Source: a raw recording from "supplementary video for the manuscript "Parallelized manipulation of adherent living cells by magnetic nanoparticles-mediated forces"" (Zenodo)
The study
The authors load adherent cells with magnetic nanoparticles, plate them on an array of micromagnets and film them to test whether magnetic forces on the internalised particles affect the cells. The supplementary videos cover HeLa cells, SH-SY5Y cells, mouse cortical neurons and PC12 cells.

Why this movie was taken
It is the undifferentiated human SH-SY5Y neuroblastoma example, a field selected by the authors, with no nanoparticle-free control movie. Cells took up rhodamine-labelled, poly(acrylic acid)-coated maghemite particles (8 nm cores, 2 mM, 18-24 h) by endocytosis. Grey is transmitted light; red is particle fluorescence. The central black block is an opaque permalloy pillar, 100 µm wide, on a fibronectin-coated PDMS array; the flat box on it covers a label. A 100 mT field along the image's vertical axis makes the top and bottom edges the poles, with gradients of 1,000-10,000 T/m within tens of µm. 37 C, 5% CO2, about 0.53 µm per pixel, 379 frames, 5 min apart. Frames 1-289: field on, 1 h to 25 h of exposure. Frames 290-379: magnets removed, 0 h to 7 h 25 min on a restarted clock. The pause between is unknown; at the join the view shifts and red scaling changes, so red brightness cannot be compared across it. Compressed overlay, red uncalibrated; the first hour of exposure is not shown.

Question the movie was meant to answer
Do the position, shape or movement of the cells and the distribution of red signal relative to the pillar change while the field is on, and do they change after it is removed?

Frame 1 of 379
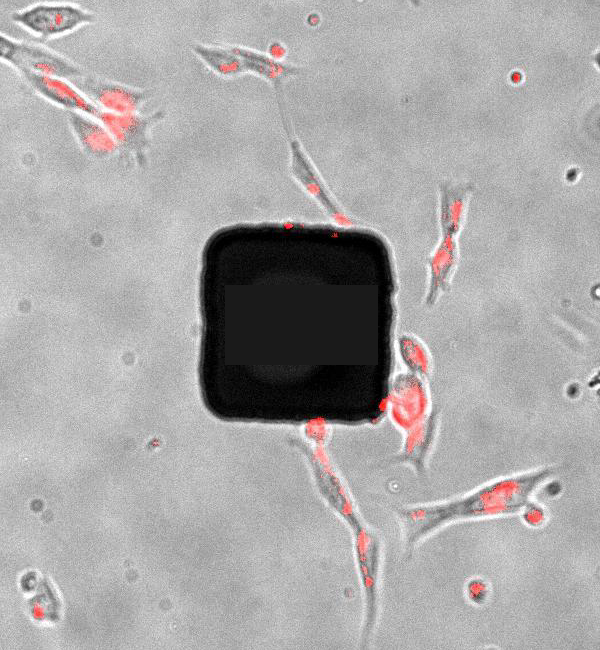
SH-SY5Y neuroblastoma cells crawl by gripping fibronectin through integrins, extending actin-rich protrusions and pulling the rear along with actomyosin. The particles they swallowed should sit in endosomes and lysosomes, which dynein and kinesin normally carry along microtubules, often gathering them near the nucleus. The magnetised pillar adds a competing force: endosomes close to either pole should be pulled toward it, and the question is whether that pull merely shifts the cargo or also drags, deforms or steers the cell.

After an hour of field, the cells are attached and mostly spindle-shaped or bipolar, with thin processes, so particle loading has not prevented spreading. Rhodamine lies in discrete clumps within cell bodies, including cells far from the pillar, consistent with vesicular storage. At the upper pole, an elongated cell touches the edge with a labelled tip, while a second clump stays back in its body. At the lower pole, a rounded, heavily labelled body abuts the edge at the end of a cell chain, and another loaded group hugs the nearby corner. Label at these contacts fits magnetic capture, but chance settling or adhesion to the wall could also place cells there, and the first hour is unseen. Small labelled specks on the pole edges may be free particles or cell debris.

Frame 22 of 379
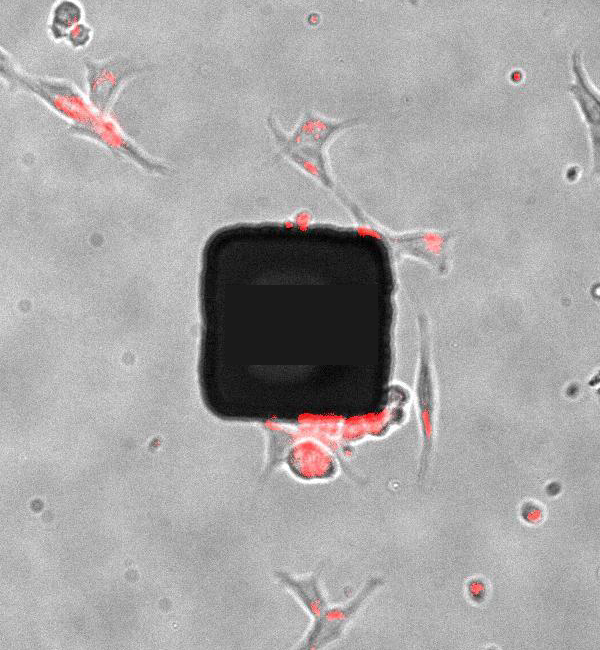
Near the lower pole, cargo now separates from the rest of the cell, fitting a magnetic pull on loaded endosomes. Over about 1 h 45 min, the heavily loaded cell at the corner moves onto the pole face: its label packs against the edge while label-free, rounded lobes trail around the corner. Blebbing or damage could also contribute to those lobes.

The longer move is probably the cell's own work. The large spindle cell touches the pole-attached neighbour, stretches, lets go of its far end within 5 min and rounds up beside the lower pole some 15 min later. It started beyond the steepest gradient, so actomyosin retraction along an adhesive contact explains this better than magnetic dragging.

Pole contact is not inevitable: the chain's outer cell crawls away, and a loaded spindle stays alongside the flank. Another loaded cell crawls to the upper corner and joins the cell there with its label still in its body. The fastest step toward a magnet looks passive: a round labelled body clinging to an upper cell vanishes and a matching one appears on the upper edge, about 60 µm away, within 5 min. That suits a loosely held, loaded fragment pulled through the medium better than crawling.

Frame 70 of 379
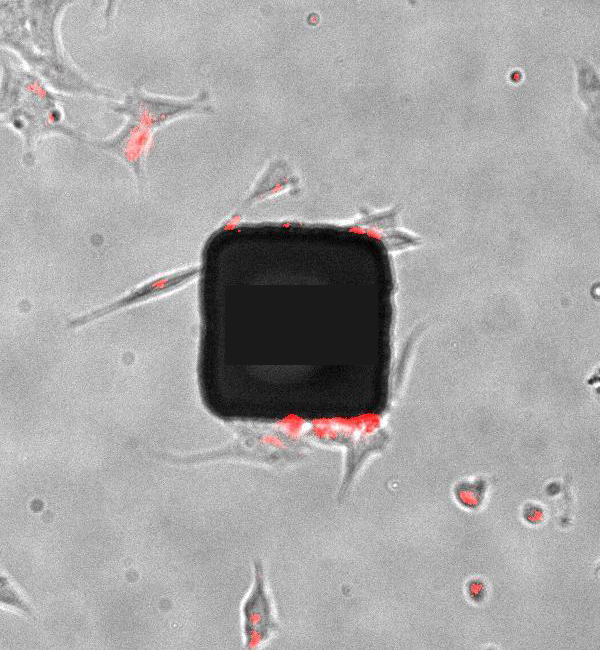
The cells at both poles go on crawling while much of their cargo stays at the magnet, so here the field seems to redistribute endosomes more than it stops motility. At the lower pole, the rounded cell spreads again within about 40 minutes, so its rounding was reversible. The group then sends nearly label-free processes outward while rhodamine packs into a band on the pole face. The flank spindle slides to the corner and joins them, its label ending up at the edge.

Capture is neither complete nor clearly permanent. At the upper pole, a cell whose label sits on the left corner snaps back within 5 minutes, carrying part of that label in its trailing tip and leaving part on the edge; contractile recoil can therefore pull cargo off an active pole. A loaded spindle also moves away from that corner and later touches the non-pole flank. Small clumps lie away from the lower pole, perhaps held by motors or carrying fewer particles.

Farther out, active migration dominates. The lower cell extends a label-free process whose swollen tip reaches the pole face, but the shaft thins and breaks behind the tip within about 20 minutes and the cell draws back with its label. The upper-left cell approaches, then backs off.

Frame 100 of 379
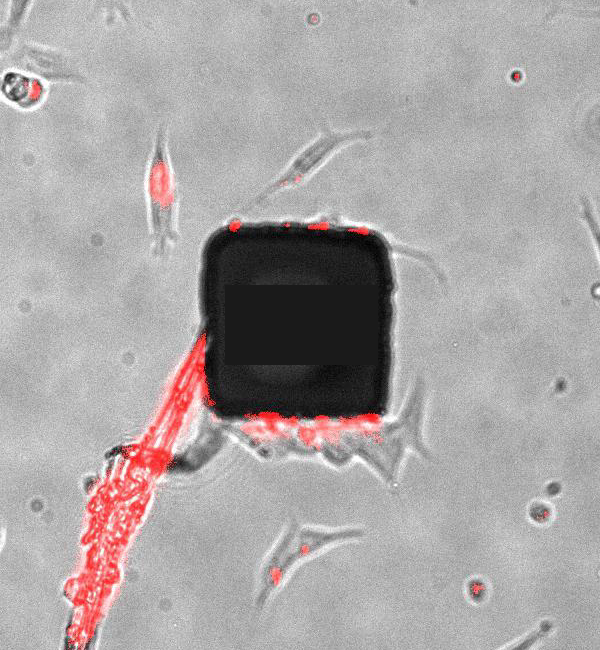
Contact and adhesion still govern how these cells move, while cargo near the magnet stays put. The lower cell extends a process that meets the pole group after about 1 h 40 min, then lets go within 25 minutes and turns aside. Its two label clumps stay inside it throughout, so reaching toward the pole did not lead to capture.

At the upper pole, one cell stretches away, leaving a label clump at the corner and keeping only specks in its body. A thin tail still points back to the clump, so it may be tethered cargo or shed material. The upper-left cell leaves its neighbours and crawls alone with its label mid-body, as expected beyond strong gradients.

The loaded flank cell slips out of view against the wall, and a similar one later spreads lower down. The huge labelled strand now covering that area is probably an autofluorescent fibre, not a cell or captured cargo, so nearby label is unreliable. A neighbour at upper left rounds up, from division or stress.

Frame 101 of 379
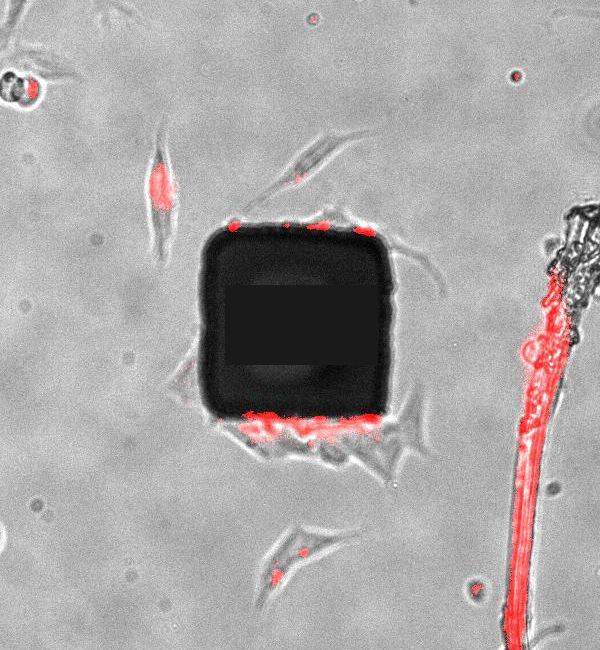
The cells hold their grip on the substrate, and the magnet keeps its cargo, while the strand sweeps to the opposite side of the pillar within 5 minutes. That speed supports a loose, drifting fibre, and its departure shows that the pole was not holding it.

Its removal uncovers a flattened cell against the non-pole flank, spread into a triangle with only faint specks of rhodamine. The strong label seen along that wall a frame ago has gone, so most of it probably belonged to the fibre. The dense bands at both poles stay put, as expected for cargo or particles held in the steep gradients there.

The cells otherwise make small, self-driven adjustments: a thin protrusion rises from the upper pole edge, and the solitary spindle draws its frayed lower end into a taper. The rounded upper-left cell stays rounded and lobed, with label in one part, so division and blebbing remain unresolved.

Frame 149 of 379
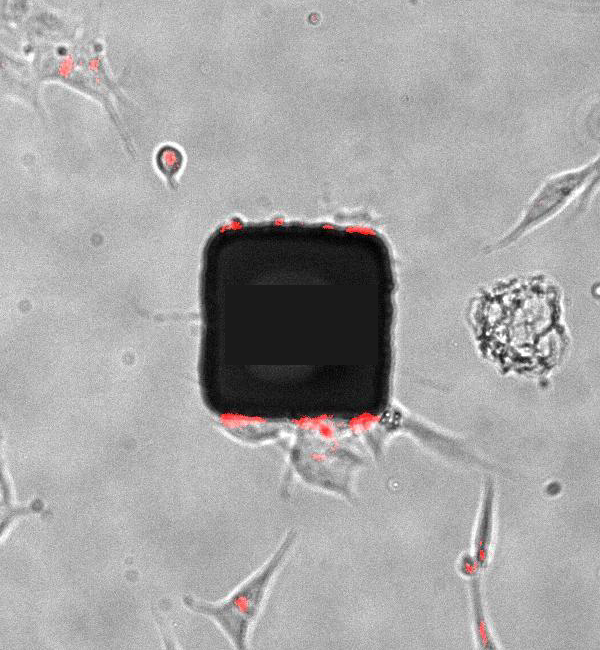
The upper pole now takes most of one cell's cargo in a single step. The solitary spindle near the upper-left corner shortens and rounds within about 2 h with label filling its body. Nearly an hour later the label bulges sideways, and within the next 5 min most of it is gone: a label-poor body stays in place while a loaded lump sits on the pole corner about 30 µm away. That is too abrupt for crawling and fits a loaded piece, or a daughter, breaking loose and being pulled across; gradients of this size can overcome viscous drag on particles (PMC8946034). No furrow is seen, so fragmentation and division both remain possible. The lump stays at the corner; the label-poor body briefly elongates, then rounds on a short stalk.

Also at the upper pole, the cell that had stretched away returns, and label concentrates at the edge. Its neighbours then withdraw to a ragged fringe, perhaps hidden against the pillar; thin processes emerging from the flanks would fit that.

Lower-pole cells keep spreading outward with most label at the edge, but a few clumps lie deeper. The cell below gathers its label into one central clump, consistent with dynein transport. At lower right, a previously stationary loaded body shifts when a crawling cell reaches it.

The rounded upper-left cell becomes a doublet with label in both halves, and both halves flatten within about 25 min, favouring division over death.

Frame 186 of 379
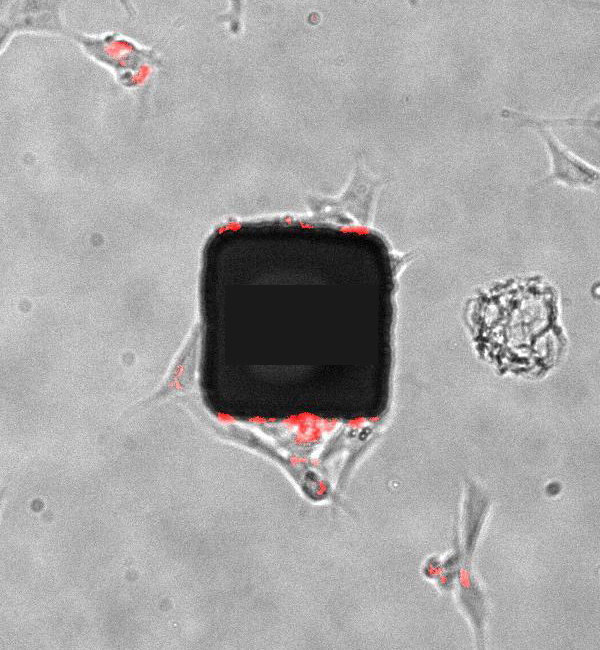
Rounding near the magnet now loosens loaded bodies, and the poles collect them. The cell below again reaches the pole group, keeps contact, then within 5 min shortens into a round body at the group's tip. Five minutes later it is a tight doublet with rhodamine in both halves. The halves part about 40 min after that, and in the next 5 min the upper half's label disappears from there while a mass of label appears on mid-pole, about 25 µm away. That fits a division whose loaded daughter, or its cargo, is captured; mitotic cells dismantle focal adhesions (PMC9106588). A compact body with less label stays at the tip.

Near the upper-left corner the rounded body loses its stalk, and 5 min later a similar body sits on the pole corner about 40 µm away with label pressed against the edge. Some 40 min later the body is gone as a drifting fibre passes, but label remains.

Contact and tension also move cells. A nearly label-free cell leaves the lower-right corner and joins the pair beyond. A lightly loaded spindle crawls onto the non-pole flank, keeping its label off the wall. On the opposite flank a nearly label-free spindle grips the wall with a process, loses its rear link and is pulled to the wall within about 15 min, which magnetism cannot readily explain. At the upper pole a cell spreads out again while label stays at the edge.

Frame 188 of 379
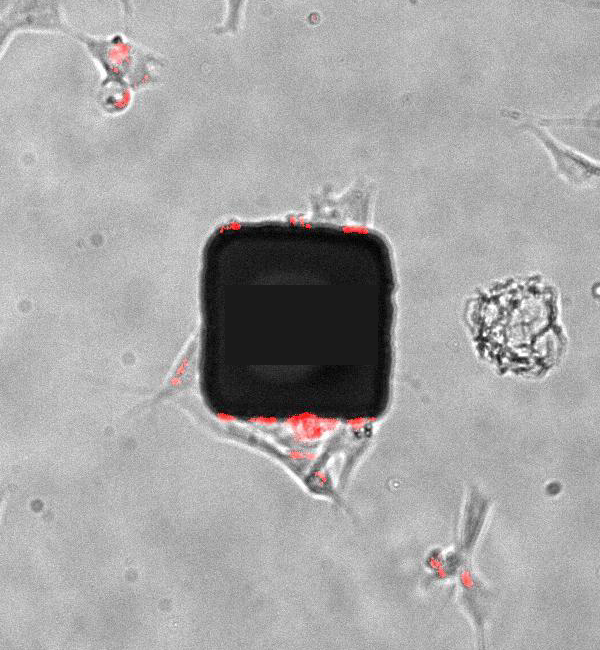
These cells reshape their edges within minutes while the cargo at the poles hardly moves, so the magnet seems to hold label without freezing the actin cortex. The upper-pole cell pulls in its pointed tip and spreads a blunter, ruffled front, fitting rapid actin turnover, with no accompanying shift of label at the edge. On the flank beside it, the last visible part of the spindle that had just recoiled to the wall goes out of sight within 5 minutes, probably drawn against or behind the opaque pillar.

At the tip of the lower-pole group, the compact labelled body flattens and its label moves slightly inward, as expected of a cell re-adhering after division. The large mid-pole clump stays in place.

Far from the pillar, the loaded upper-left group changes most: a rounded labelled body that already overlapped the cell's edge is hidden against it for one frame, then stands out on another side, joined by a narrow neck. It is therefore more likely an attached body being swung about by the cell than a newly formed bleb; a dying cell, fragment or rounded neighbour would all fit. The distance makes a magnetic cause unlikely.

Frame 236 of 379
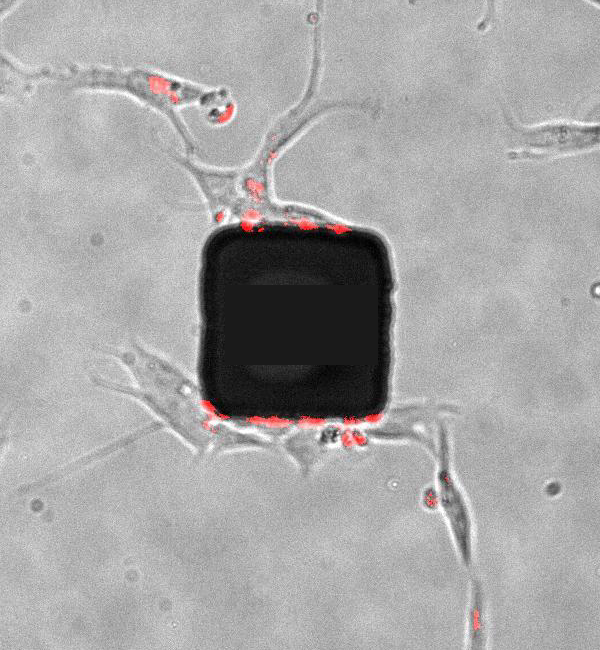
Capture of cargo inside a still-attached cell is clearest in one that seems to have delivered itself. The lightly loaded flank spindle crawls up the non-pole wall for about 2 h, keeping its label mid-body, then reaches the upper corner, and within the next 30 min label masses at the pole edge. Its own traction probably brought it there, with the steep gradient then drawing in its endosomes. Capture stays incomplete: about 80 min later a clump lies about 25 µm out. By then a long cell from above has joined the group, so motor transport or cargo from that cell could explain it.

At the lower pole, the group's tip retracts and the mid-pole clump thins into a band, while a rounded labelled body emerges from the group, moves along the edge and ends beside the lower-right corner. A broad, nearly label-free cell spreads from the left corner, its label still at the edge.

Farther out, cells link into chains by contact. The upper-left cell elongates with a small labelled sphere on its end; that sphere's persistence for about 4 h argues against an ordinary bleb and favours a dying cell or fragment.

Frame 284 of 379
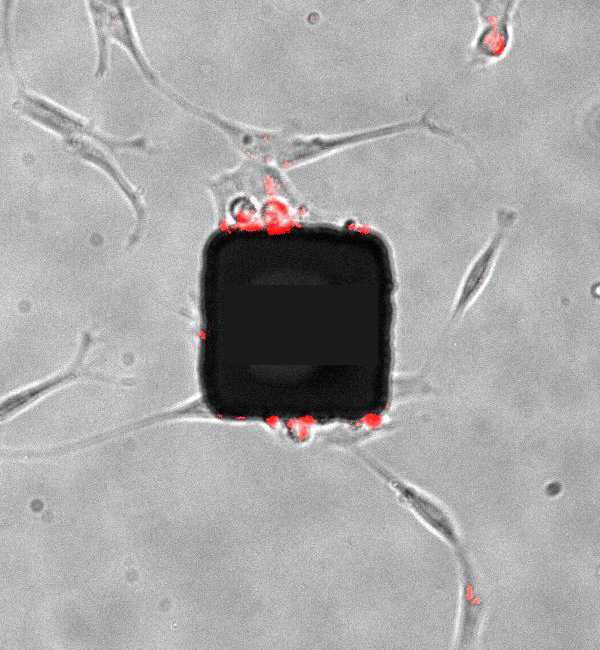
The upper pole collects loose, loaded bodies quickly, whereas cargo inside a spread cell comes in slowly. The loaded upper-left cell crawls to the pole group along its contacts within about 80 min. Early on, the labelled sphere at its tip touches the group and vanishes, and within the same 5 min label gains at the pole edge, suggesting capture of the sphere. The cell's own label stays roughly 30-50 µm out for nearly 2 h after it arrives, then drains to the edge during the last 50 min while label-poor processes stay stretched outward.

Before that, a dense mass builds on the pole within about 25 min while the cell's own label column hardly shrinks. Most of the mass therefore probably came from elsewhere: rounded, labelled bodies gather at the left corner at that moment, from mitosis, blebbing, dying cells or cargo emerging from behind the edge; the frames do not decide.

Capture still does not hold whole cells. The broad cell at the lower-left corner climbs the non-pole flank carrying only specks, and a nearly label-free spindle crawls from the lower-right corner past the opposite flank, a thin tail still running back toward it. Label remains along the lower pole, so these cells may have left cargo there, or never carried much.

A loaded newcomer at upper right touches a long process from the group, then rounds and stays out.

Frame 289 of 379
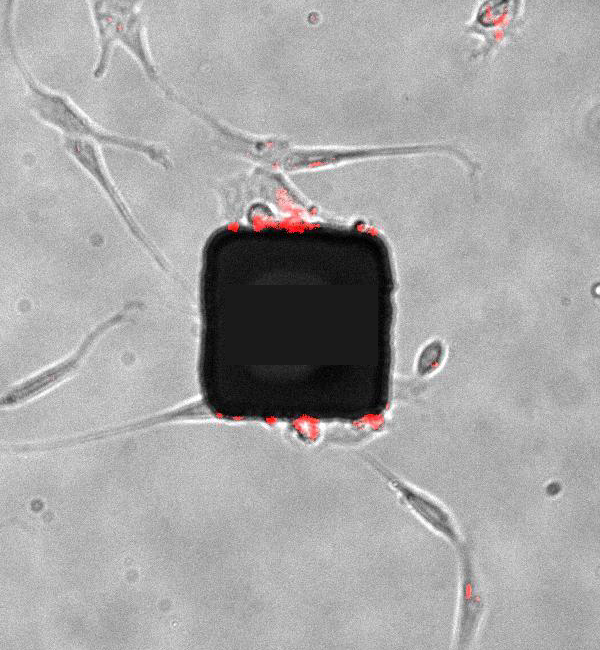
At the end of the field-on period, stored tension moves a cell faster than it crawls. The nearly label-free spindle beyond the non-pole flank first edges outward, then loses its outer grip, shortens into an oval and travels about 70 µm in 15 minutes, back along its own thin tail to a process by the flank. Actomyosin and elastic recoil along a surviving attachment explain this best: the cell carries only specks and its path does not lead to a pole face.

At the upper pole, one rounded labelled body flattens and its rhodamine merges into the edge mass, so its rounding probably reversed, though rupture is possible. Meanwhile a label streak forms in the long cell some 40 µm out, perhaps by motor transport, while lower-pole cargo barely moves.

Active motility continues: the loaded upper-right cell withdraws outward, while an upper-left cell extends a process to the flank.

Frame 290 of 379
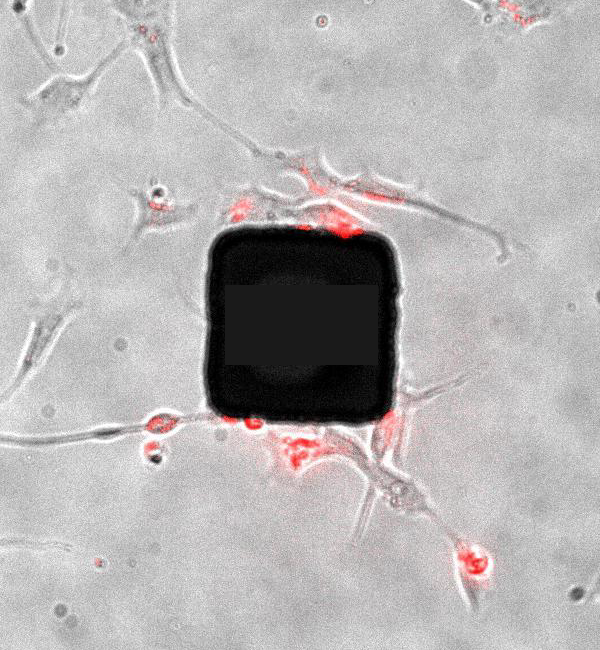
With the external magnets gone, the soft permalloy should lose most of its pull, leaving motors and cell traction to decide where endosomes sit. Cargo is already looser at the lower pole: the main rhodamine cluster lies roughly 5-27 µm off the edge, as separate grains inside a spread cell rather than a mass packed against the wall, although one rounded labelled body and small patches still touch that edge. At the upper pole one clump sits off the left corner, while a dense mass still touches the edge. Some particles may remain adherent or clustered, or may not yet have moved.

The cells stay attached and spread, with long processes, so a day of field has not visibly stopped them adhering. The hooked process above the pillar persists, but most neighbours have rearranged during the unrecorded pause, including the oval cell by the flank, which is no longer identifiable. Release, crawling or new arrivals could therefore explain the cargo's position. The fainter label now visible in several cells may only reflect the changed fluorescence scaling.

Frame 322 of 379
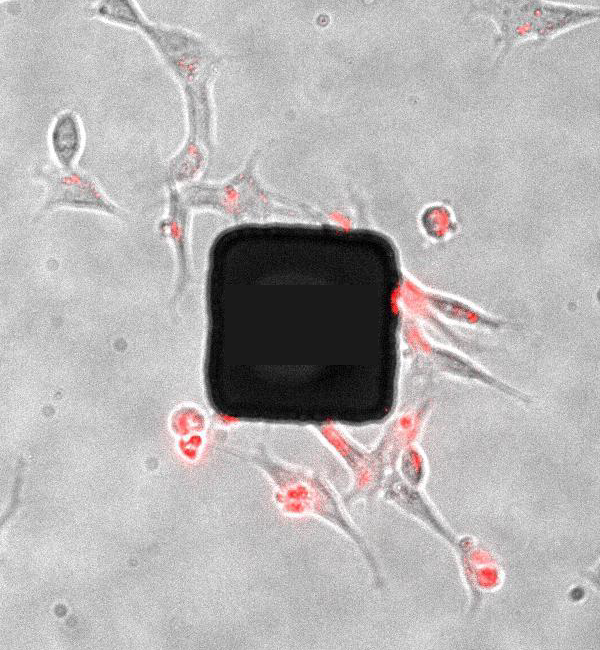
With the field off, cargo leaves the pole edges and travels with its cell. Label beside the upper edge falls to a small fraction within about 40 minutes, and beside the lower edge within about 70 minutes. The loaded cell at the upper pole rounds the corner within that first hour and moves on down the non-pole flank, taking its rhodamine along. At the lower pole, the main cluster ends mid-body in a spindle about 40 µm out. This fits release of endosomes to motors and cell traction, though field-on cells also crawled away with some label.

Release is not uniform: one small deposit stays by the lower-left corner, and a clump reappears on the upper edge, perhaps through wall adhesion, residual magnetisation or a passing cell. Dense label also ends against the non-pole flank, so packing on a wall alone does not prove magnetic capture, which weakens my earlier pole-contact evidence.

The lower-left spindle retracts its long process over about 2 h and becomes a rounded, labelled doublet with the neighbouring body. A cell above the opposite corner appears to round, spread and round again; division, stress or death remain possible.

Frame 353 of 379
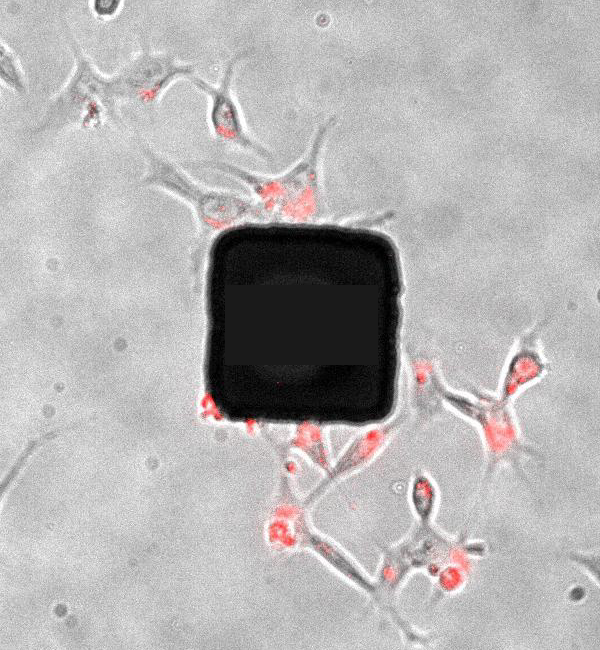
With the field off for over 5 h, cell traction and endosome transport seem to set where cargo sits. Cells unpack the dense label from the non-pole flank within about 50 min as they spread away, and it ends inside a star-shaped cell, about 35 µm out after an hour or so and 55 µm at the end. At the upper pole, a spreading cell lifts its clump 15-25 µm off the edge, so wall adhesion there was reversible.

Closeness to a pole no longer needs a field: one lower-pole cell lets its label stretch outward, then shortens, probably by actomyosin contraction, and label gathers at the edge again. A neighbour loses its upper attachment and recoils into an oval.

Farther out at upper left, a nearly label-free cell rounds, becomes two touching bodies, and both elongate and move away within about 40 min, which probably is a division, although a flat neighbour beneath complicates the count.

The rounded cell above the upper-right corner spreads without visibly dividing, so it was alive, migrates to the flank group and shortens again. The lower-left doublet turns granular and lobed, then slips from view within 5 min, leaving labelled patches around the corner. Concealment against or behind the opaque pillar fits those patches; detachment or death is not shown.

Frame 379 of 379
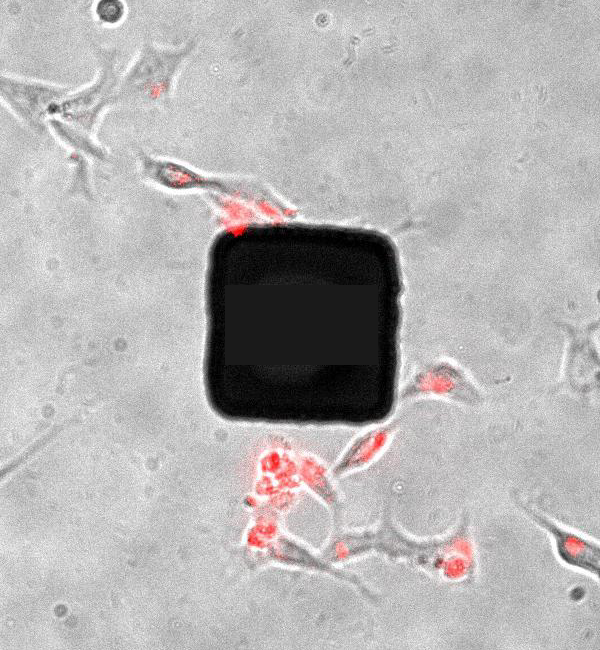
By 7 h 25 min after field removal, cells have carried or dragged the remaining lower-pole label off the edge, while a dense patch has formed at the upper edge. The lower face clearing fits loss of magnetic holding, but its last step looks mechanical. The upper patch gathers after one cell in that group rounds against the corner; a loaded cell that joins from above keeps its label in its own body. Crowding or wall adhesion can therefore mimic capture, although residual magnetisation remains possible.

The lobed, labelled mass reappears from behind the lower-left corner within 5 minutes, so it had probably been hidden by the pillar. It stays there for nearly an hour, then shifts some 35 µm off the edge within 5 minutes alongside the spindle touching it, probably dragged by contraction.

A clear division occurs farther out: a nearly label-free cell rounds, becomes two bodies joined by a thin bridge, and both flatten within about an hour.

The stalked oval cell switches attachment and pulls up to the flank cell, where the two become indistinguishable. Other loaded cells migrate away. Motility therefore persists, but without unloaded controls, subtler particle or field effects remain unresolved.

